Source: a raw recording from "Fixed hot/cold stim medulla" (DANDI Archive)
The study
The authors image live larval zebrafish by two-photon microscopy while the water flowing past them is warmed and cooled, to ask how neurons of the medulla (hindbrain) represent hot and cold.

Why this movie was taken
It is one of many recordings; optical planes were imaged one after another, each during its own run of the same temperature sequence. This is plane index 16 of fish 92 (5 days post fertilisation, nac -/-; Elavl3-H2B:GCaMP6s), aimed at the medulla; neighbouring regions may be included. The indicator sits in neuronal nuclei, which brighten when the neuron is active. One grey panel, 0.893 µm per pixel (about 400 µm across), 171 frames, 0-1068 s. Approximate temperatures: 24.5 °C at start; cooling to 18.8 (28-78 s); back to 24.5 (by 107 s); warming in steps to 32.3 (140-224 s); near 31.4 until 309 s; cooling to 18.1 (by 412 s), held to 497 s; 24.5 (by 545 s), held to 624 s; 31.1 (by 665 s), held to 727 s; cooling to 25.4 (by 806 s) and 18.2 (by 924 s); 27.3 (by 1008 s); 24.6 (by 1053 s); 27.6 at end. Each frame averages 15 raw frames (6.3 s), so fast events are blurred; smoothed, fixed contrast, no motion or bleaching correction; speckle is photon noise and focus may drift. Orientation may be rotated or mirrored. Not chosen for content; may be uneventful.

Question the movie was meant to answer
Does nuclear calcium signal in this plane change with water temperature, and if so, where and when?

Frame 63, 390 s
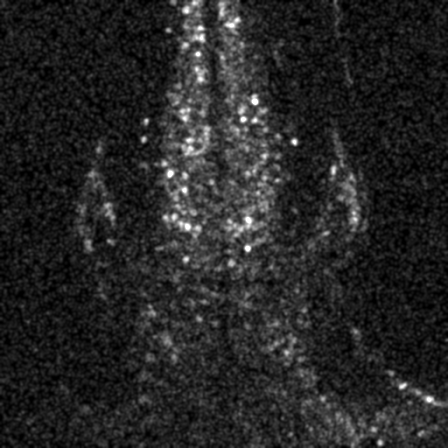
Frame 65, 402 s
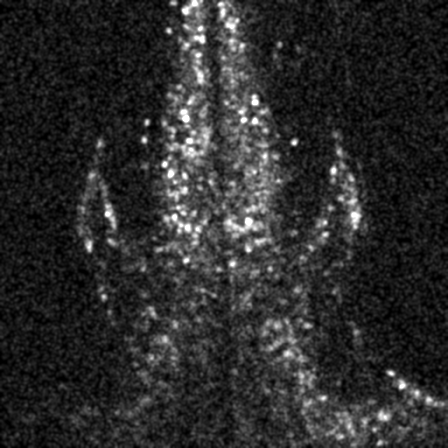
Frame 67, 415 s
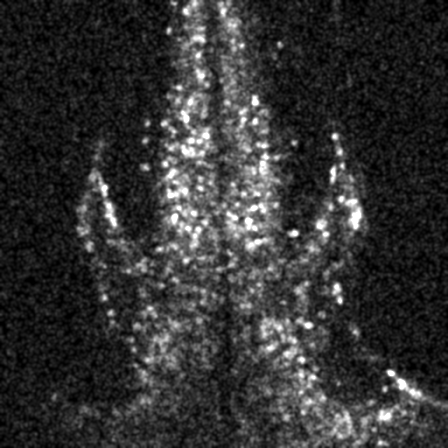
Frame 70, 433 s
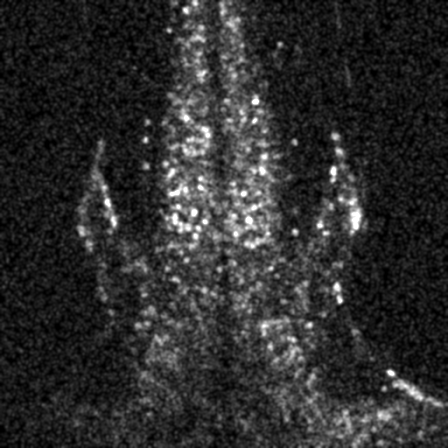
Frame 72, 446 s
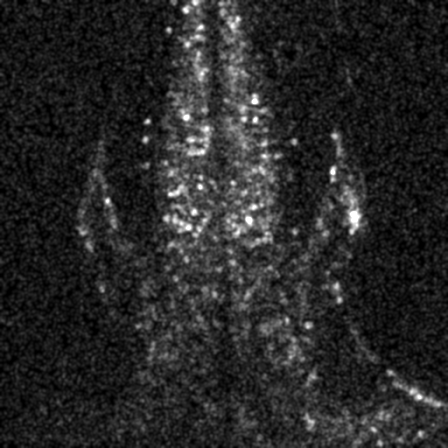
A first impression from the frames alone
A smaller group turns on above baseline temperature during steep cooling from warmth and falls quiet when cooling slows. Seen: narrow-end nuclei brighten from about 327 s and the mid-column cluster by 358-364 s. Both regions brighten again at 773-798 s, at an estimated 26 °C, and most are dim by 823 s while the water barely cools. Inference: these could be neurons for cooling rate, or for cold relative to recent warmth, distinct from the threshold population. They show no comparable activity in the last mild cooling, so rate alone may not suffice. Depth shift with temperature is a rival.

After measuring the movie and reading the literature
Some brain cells respond when warm water cools
In one plane of a fish larva's hindbrain, 29 counted cells lit up while water cooled from 31 °C although it was still as warm as the starting level, and 25 of them did so again in a second cooling and went quiet once cooling slowed, while most cold-responsive cells waited for colder water.

The decisive experiment is not in this dataset: there is no equal-rate cooling from different plateaus, no inert marker, no tail record and no flow record. What follows is therefore a secure description with an unsettled cause.

Most cold-responsive nuclei in this plane wait for cold. A smaller set does not. Using the first half only, I chose 29 nuclei that brightened at 345-366 s, while water cooling from 31 °C was still at or above the resting 24.5 °C. In the unseen second half, 26/29 came on again, 25/29 went off by 840-866 s and 0/29 responded in the last mild cooling. At about 24.5 °C their mean was 0.373 during cooling from warmth and 0.021-0.048 in four other epochs. Onset was at 27-29 °C from a warm hold and 21-22 °C from 24.5 °C; the shift held in 23/23 measurable nuclei in the held-out pair. All 11 narrow-end nuclei and both counted mid-right nuclei behaved this way. Two corrections: most also respond to cold itself (25-26 of 29), and activity fades over tens of seconds, 11/29 being still raised averaged over 815-828 s.

Movement in depth was the main rival, and it is real: the image shifts with temperature (r = 0.85) and hot plane 8 resembles resting plane 9. Matching frames on the plane 8 depth proxy leaves 0.313 against 0.034; planes 8 and 9, matched on their own proxies, keep the difference (0.256 against 0.075; 0.249 against 0.037). Against this, the main movie's own proxy did not overlap between bright and quiet frames, so it could not clear depth there. In this plane 53 nuclei went off and 2 came on.

What is computed is not established. Temperature alone, rate alone and distance from a slow average predict the second half poorly (R2 0.50, 0.44, 0.43); temperature with rate or a short average reaches 0.63-0.68, with unstable time constants. The silent mild cooling argues that rate alone does not suffice. Motor activity and flow remain untested; the nuclei do fluctuate together during cooling.

Repeats: clear in planes 8 (48/71) and 9 (76/108) of the same fish, partial in plane 0 (34/56); fish 88 mostly failed to switch off (37/103) and fish 76 drifted too much. So the pattern is shown for one fish. The nearest paper opened describes level-like, rate-like and mixed thermal neurons in flies (PMC10624821); what remains new is only this vertebrate case, and I score it as a new case of a known kind.

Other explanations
1) Depth shift with temperature (about 0.15 as main cause). For it: image y-shift follows temperature (r 0.85 main, 0.71 and 0.86 planes 8 and 9); plane 8 in the second hot hold matches resting plane 9 (0.64 with 110-135 s) better than plane 8 at rest does (0.53), so a real shift of roughly a plane step; and the main movie's own texture proxy does not overlap between bright (0.61-0.68) and matched quiet frames (up to 0.52), giving 0 matched pairs. That proxy's templates come from activity epochs, so it may carry activity. Against it: y position equal at 797 and 822 s (-0.2, 0.0 px); with the plane 8 proxy matched, signal is 0.313 in cooling from warmth and 0.034 in quiet frames (33 pairs from 8 and 7 frames); in planes 8 and 9, matched on each run's own proxy, 0.256 against 0.075 and 0.249 against 0.037 (25 and 62 pairs); nuclei were still bright at main proxy 0.52 and 0.56 (483 and 910 s); 53 nuclei go off at 823 s and 2 come on. In planes 8 and 9, however, 45 and 44 come on against 108 and 156 off, so exchange does occur there.
2) Absolute temperature threshold: rejected for the 29 (0.373 against 0.021-0.048 at the same temperature); fits most others better.
3) Cooling rate alone: against, 0/29 in the mild cooling, and 19/29 active late in a steady 18 °C hold.
4) Motor activity triggered by cooling (about 0.2): frame-to-frame changes correlate across nuclei (0.37 and 0.19 in coolings, 0.00 at rest). Untested.
5) Flow or mechanosensory response (about 0.1). Untested.

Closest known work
PMC10624821 (passages opened), nearest: fly thermosensory projection neurons range from non-adapting thermometer cells to cells following rate of change, and some third-order cells mix rate with more firing in cold. Same: level-like, change-like and mixed cells. Differs: insect, much faster changes, onsets to heating as well as cooling. Left as new: only the case, in larval zebrafish hindbrain nuclei, of onset temperature shifting with the previous plateau.
PMC12151342 (passages opened): larval zebrafish neurons with mixed temperature and behaviour selectivity; passages read do not describe cooling from warmth.
PMC13171105 (passages opened): mouse cold-selective lamina I neurons; notes Trpm8 afferents are likely to have adapted at steady skin temperature; no history test in passages read.
PMC10572325 (abstract start only): fly larval cold sensory neurons burst during fast temperature drop.
PMC10770330 (abstract start only): worm neurons for rapid cooling.

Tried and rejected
Depth as sole cause: real shift, tested by y-shift, cross-plane matching and matched pairs; two of three proxies reject it and the main movie's own proxy cannot. Circular selection replaced by first-half selection. Matching on temperature and both proxies: 0 pairs. Other spots visible at rest, used as a rough inert control, fell from 0.049 to 0.035, a drop of about a quarter, against a ninefold drop in the 29. Bleaching: signal returns at 895-965 s. Fish 76 not usable. Time constants not claimed. Raw frames were averaged in 15s, smoothed and 8-bit contrast-limited with some saturated nuclei: this blurs timing to 6.3 s and clips the brightest peaks, but cannot create an epoch-specific tenfold difference at equal temperature; each movie is one plane, not a projection. A check failed on a function argument and was repeated as 14.

